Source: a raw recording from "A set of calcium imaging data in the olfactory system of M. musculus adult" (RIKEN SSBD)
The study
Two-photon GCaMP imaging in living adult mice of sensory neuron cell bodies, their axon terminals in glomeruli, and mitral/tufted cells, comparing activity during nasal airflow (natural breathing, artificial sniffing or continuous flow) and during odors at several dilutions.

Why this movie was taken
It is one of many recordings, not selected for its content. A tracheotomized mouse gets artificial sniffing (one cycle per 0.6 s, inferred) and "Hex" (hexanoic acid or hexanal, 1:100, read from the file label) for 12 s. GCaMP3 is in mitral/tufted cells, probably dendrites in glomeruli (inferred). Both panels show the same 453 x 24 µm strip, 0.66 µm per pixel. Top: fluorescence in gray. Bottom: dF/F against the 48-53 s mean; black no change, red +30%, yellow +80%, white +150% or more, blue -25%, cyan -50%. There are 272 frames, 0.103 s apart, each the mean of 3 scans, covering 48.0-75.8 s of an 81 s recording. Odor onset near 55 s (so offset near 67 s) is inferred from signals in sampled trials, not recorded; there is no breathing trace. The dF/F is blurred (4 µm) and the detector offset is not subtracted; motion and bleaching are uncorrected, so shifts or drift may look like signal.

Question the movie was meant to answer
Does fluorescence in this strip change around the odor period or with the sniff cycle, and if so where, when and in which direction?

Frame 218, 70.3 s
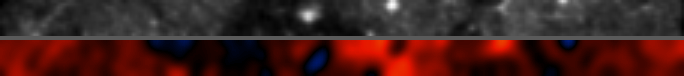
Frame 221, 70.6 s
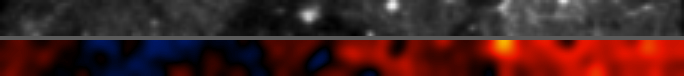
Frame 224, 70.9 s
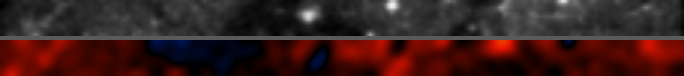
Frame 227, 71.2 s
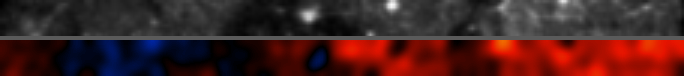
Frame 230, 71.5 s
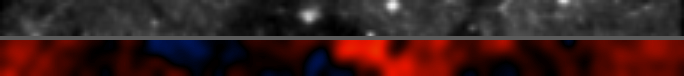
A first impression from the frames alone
The odor-acquired anti-phase timing outlasts the odor response by seconds. From 69.4 to 75.8 s the two zones still alternate, although the flank's pulses shrink to resting size and its mean sinks below baseline. Before odor, pulses of similar size and the same 0.6 s period were nearly synchronous. The same weak sniff drive therefore yields different timing before and after odor, a short-lived memory of the stimulus in phase rather than amplitude. Plausible causes are lingering odor, a depressed early input that leaves only a late one, or lasting sniff-locked inhibition. The persistence is a separate question from how the shift arises, because a trace of odor cannot easily explain opposition once the mean is below rest.

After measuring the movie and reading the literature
Reversed sniff timing outlasts an odor by seconds
In four of four recordings of one patch of mouse smell-processing brain, a strongly odor-driven zone kept pulsing about half a sniff out of step with its neighbors for six seconds after a 12-second odor should have ended; whether leftover odor or lasting inhibition causes this is untested.

The deciding tests (odor vapor, breathing trace, sensory-axon timing, a blank trial) cannot be run on these files, so only the timing change is shown; its cause is inference.

The strip holds zones that pulse once per 0.6 s sniff. At rest the left zone (L), far-left zone (FL) and strong right zone (R) pulse nearly together. During hexanoic acid or hexanal R brightens more than threefold and pulses nearly opposite L. The first reader noticed that the opposition continues after the odor.

It does, in 4 of 4 trials and 20 of 20 post-odor windows of 1.2 s, with R lagging L by 196-231 degrees. Every trial starts near in-phase, so this is not drift. From before to after odor R moves 161-181 degrees and L advances 26-42, while FL stays within 11 and serves as a clock. Sniff-locked movement is about 0.05 px, and trial 9, with almost no drift, shows the same. Averaging three scans treats all zones alike and cannot invert one.

The note needs corrections. R's mean is below rest in only 4 of 20 windows, in 2 of 4 trials. Its pulses stay larger than at rest in 3 of 4 trials over the whole period. And timing is not merely kept: R is 43-67 degrees later after odor than during it.

'Memory in phase rather than amplitude' is not established. R's leftover pulse follows its leftover brightness: r=0.95 across trials within a time window, but 0.53 once trial and window are both removed. L ends below its old baseline with smaller pulses, while FL keeps its pulse, which suggests local depression. A residual odor drive on a lowered floor could then oppose L even below rest. A fading opposed signal fits with or without the resting rhythm beneath it.

Against this, R still pulses at 0.06-0.09 when its mean is at rest, and its pulse reaches zero only by extrapolation to means of -0.21 to -0.46, mostly deeper than anything observed. Trial 9 lies below the other trials, and the fitted survival of the resting rhythm is inconsistent. M, also odor-driven, does not clearly invert, but its resting rhythm is weak.

I favor residual late-arriving odor drive with depression of ordinary input (about 55%), with phase-locked inhibition the main rival (about 28%).

The nearest opened paper, PMC13066794, reports inverted post-odor afterimages in mouse glomeruli; sniff-phase inversion is what remains. The probable source, Iwata et al. 2017, could not be read. All four trials are one field, probably one mouse.

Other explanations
1. Lasting sniff-locked inhibition in the bulb (about 28%). Seen for: means of R (trials 8, 9) and L fall below rest; the opposed pulse persists at rest mean. Known for: ON glomeruli are suppressed after odor (PMC13066794). Against: R's pulse shrinks as its mean falls; not decisive, since inhibition may also fade. Not separable without sensory axons.
2. Early input depressed, an ordinary late component exposed (about 14%). For: pulse persists when mean is at rest; L also changes timing. Against: in trial 9 R falls to 0.024-0.031, so no stable late component there.
3. Motion, focus, trend removal, indicator or display saturation (about 3%). Against: controls in checks, FL level within 11 deg.
4. Slow drift unrelated to odor: not supported, 4 of 4 trials start near in-phase.
Could processing produce it? Averaging 3 scans (0.103 s) leaves about six samples per 0.6 s cycle and treats all zones alike, so it cannot invert one zone; it blurs timing. One focal plane of 24 um height cannot exclude a slow focus change in mean brightness, but sniff-locked movement is too small. The excerpt ends at 75.8 s, so the time of return is unseen.

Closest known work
Nearest opened: PMC13066794 (passages): mouse mitral/tufted glomerular imaging; after offset, population patterns invert through suppression of ON responders and persist for seconds, decodable up to about a minute. Same: post-odor trace and suppression. Left as new: the trace here is in sniff phase within one zone; nothing on sniff phase in the passages read.
PMC4585128 (passages): a 30 s odor reduces later glomerular responses for minutes, attributed to sensory neurons. Different: test-odor responses, not resting sniff phase.
PMC4672005 (abstract and Methods passages): mitral/tufted temporal profiles change similarly with concentration and adaptation. Different: during odor.
PMC7378796 (passages): sniff-locked phase in sensory axons and projection neurons. Different: no post-odor phase in passages read.
Iwata 2017: not available, not opened.

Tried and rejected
Fitting sniff frequency freely by window gave 1.650-1.674 Hz and a false drift in all zones; replaced by the fixed 0.6 s cycle, under which FL stays level. Asking whether the resting rhythm survives beneath the odor residue: unstable gain, BIC cannot choose. The pooled zero-amplitude floor of about -0.25 was dropped as a main argument after trial-by-trial fits gave -0.21 to -0.46. The idea that M loses its rhythm after odor was wrong: it returns to about its weak resting amplitude (0.022-0.048 against 0.024-0.043), with shifts of +72, +13, +12, +45 deg. Phase rotating back by 75.8 s: not seen. Literature searches on post-odor sniff phase found no match.

